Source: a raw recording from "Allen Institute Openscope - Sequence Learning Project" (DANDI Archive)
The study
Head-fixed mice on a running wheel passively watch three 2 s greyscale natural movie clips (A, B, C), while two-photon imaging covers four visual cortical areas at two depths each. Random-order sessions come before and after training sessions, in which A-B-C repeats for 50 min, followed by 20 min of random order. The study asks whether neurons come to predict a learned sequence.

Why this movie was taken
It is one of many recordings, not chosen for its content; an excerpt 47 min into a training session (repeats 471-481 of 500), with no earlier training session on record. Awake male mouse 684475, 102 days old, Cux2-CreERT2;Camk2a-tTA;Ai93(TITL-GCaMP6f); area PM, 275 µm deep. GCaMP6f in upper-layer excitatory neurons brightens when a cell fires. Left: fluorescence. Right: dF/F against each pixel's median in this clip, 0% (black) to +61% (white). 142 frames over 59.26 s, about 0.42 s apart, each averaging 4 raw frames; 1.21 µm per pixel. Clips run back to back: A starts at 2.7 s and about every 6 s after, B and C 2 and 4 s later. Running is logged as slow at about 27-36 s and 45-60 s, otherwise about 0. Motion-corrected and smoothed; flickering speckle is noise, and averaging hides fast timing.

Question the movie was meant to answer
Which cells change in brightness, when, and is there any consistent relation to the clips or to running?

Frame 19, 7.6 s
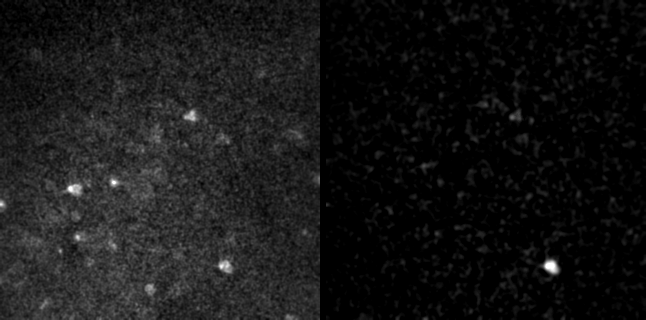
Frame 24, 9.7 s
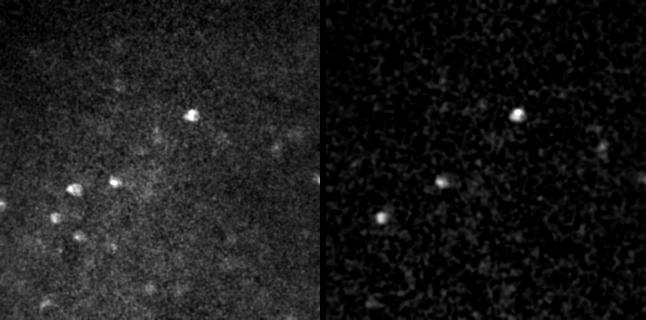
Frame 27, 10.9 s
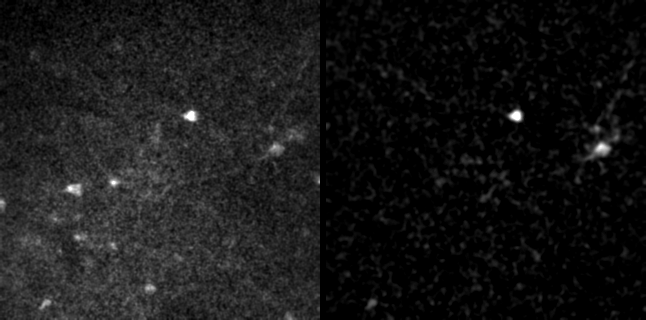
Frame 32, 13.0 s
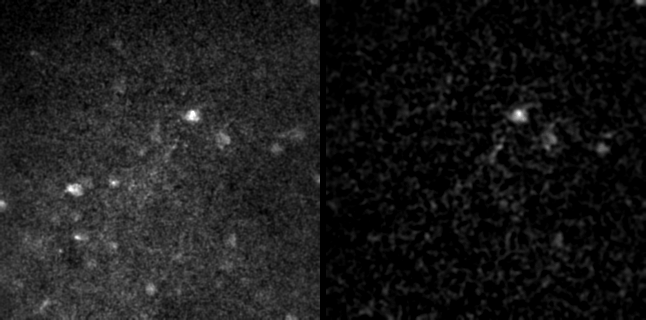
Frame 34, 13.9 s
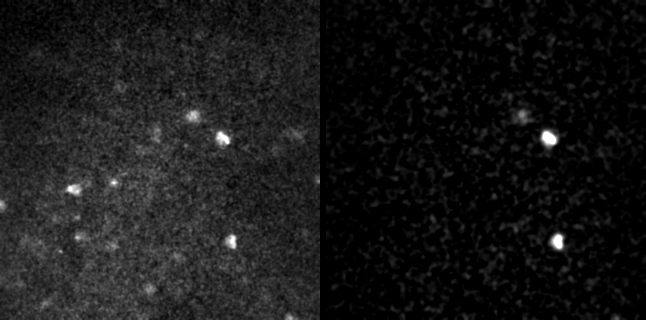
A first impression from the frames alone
A weak cell marks the C-to-A change in ten of ten cycles, starting before A. Seen: small, dim activity recurs around this change in every cycle, at rest and in running, often beginning over half a second before A; in one cycle (45.4 s) it is still visible about 0.7 s into A. It is far more regular than the bright cells. Established: natural-movie features can give reliable time-locked responses, so late C is the simplest driver. Inference: because A always follows C here, anticipation of A would look the same. The variable end of the response could carry information: a purely visual response should keep its phase, an internally timed one may jitter.

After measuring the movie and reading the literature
Clip C, not awaiting A, drives one cell
One dim brain cell that lit up late in clip C in ten of ten cycles also lit up, with similar timing but more weakly, in ten of ten showings of C in random order the day before training, so something in clip C is enough to drive it without expecting clip A.

What is not tested comes first: whether training changed this cell. That needs the random-order block after the 500 repeats, or the first repeats, and neither was available.

What is seen is firm. One dim cell near the upper margin brightens around the change from clip C to clip A in ten of ten cycles. It is half-way up at least 0.28 s before A every time and half-way down about 0.45 s after A begins. All ten C responses exceed all 19 responses to A and B. It is the most regular cell in the field. The spot is soma-shaped, and motion, repeated frames, background light, frame averaging and the dF/F baseline do not produce it. It occurs at rest and in running.

The reader asked whether the cell might expect A. In this movie A always follows C, so it cannot be told. The same field was imaged the day before in random order, with no A-B-C training on record. The two fields register well, and a soma sits at the predicted place. There the cell is above median in ten of ten C showings. Leaving out the three followed by A, the other seven still separate from the remaining clips and grey (AUC 0.96, 0 of 20,000 shuffles). Peak and fall times are close to those in training. So clip C is sufficient, and expectation of A is not needed. That the soma is the same neuron, that a late-C feature drives it, and that the tail is indicator decay are inferences.

The reader's hint about a variable end fails: the spread equals a fixed-timing simulation, and 0.2 s of jitter would have shown in 98% of runs. Smaller jitter is open, and the rise is near the upper end of the simulated range.

Several results do not fit neatly. The response was about four times weaker the day before, with lower static contrast and a running mouse. C followed by A was nominally larger even then (p 0.075, n 3). Six days later the cell is only weakly C-selective, below the largest background value. Two other C-responsive cells changed in the opposite direction. Focus, state, drift and learning cannot be separated.

The nearest opened paper, PMC8397750, reports movie responses fixed in time but variable in gain in V1; PMC10619982 shows movie tuning is usual in AM-PM; PMC10849505 shows seeming anticipation already present before training. No source paper was found. This is one cell in one mouse, an ordinary case of a known kind.

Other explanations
1. Anticipation of A creates the response. Against: 7 of 7 C trials not followed by A were above median before any training, AUC 0.96. About 1%; the remainder is mainly the chance that the soma is mismatched.

2. Visual response whose size was raised by about 480 ordered repeats. For: about 4x larger in training. Against: focus and running differ; two other cells with C responses on the random day (+101, +27) fell to +12 and 0 at mapped positions; the target was only +10 on day 107; no trend over these ten repeats (rho 0.31, p 0.38). About 15% as a contributor to size; about 4% as specific anticipation. Compatible with the main explanation.

3. Clip-change or C-offset response. Against: half-rise before the change in 10 of 10 cycles; no mean rise after A or B. About 2%.

4. Light leak, neuropil or motion. Against: radial profile, background nulls, shifts. Under 1%.

5. Running. Against: present in 5 of 5 rest and 5 of 5 running cycles. Under 1%.

6. Internally timed, jittering end. Against: fall SD equals fixed-timing simulation, and 0.2 s jitter would have been detected in 98% of runs. Smaller jitter untested. About 2%.

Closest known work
Nearest opened: PMC8397750 (Xia 2021; passages read). Mouse V1 excitatory neurons respond to repeated natural movie clips with brief episodes, precise in time but unstable in gain across weeks. Same: fixed time in a clip, changing size across days. Differs: V1, GCaMP6s, weeks, no A-B-C order. What is left as new is only one PM example in this dataset, with clip order changed.

PMC10619982 (passages read): 97% of AM-PM units tuned to movie segments; tuning intact in immobile or running mice. Differs: electrophysiology, one long movie.

PMC10849505 (passages read): V1 L2/3 sequence learning; ramping before the next sequence looked anticipatory but was present at baseline and did not change significantly with training. Differs: V1, element sequences with grey gaps. It also reports raised activity when an expected element is omitted, so real expectation effects exist in such paradigms.

PMC8397766 (search abstract only, a check, not opened): drift of V1 natural-movie responses over sessions.

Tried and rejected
Comparable clip-locked cells in two other mice: best AUC 0.90 (PM, random) and 0.75 (LM, fixed). Jitter of the end: not above fixed timing; simulation at 0.3 and 0.4 s jitter crashed and was not rerun. Trend over ten repeats: none detected. Random-day C cells traced into training: much weaker. ROI moved by 3-6 px in the random movie: C selectivity persists nearby (t up to 6.2) and the field's largest t is elsewhere, at y41 x203 (7.2), so I tested local spread: the raw difference falls from 42 at the centre to 0.2 at 10-12 px, and background at the top of the field averages -0.1. Day 107: target difference 11, above the background 99th percentile (8.3) but below the background maximum (14.0), so that repeat is weak.

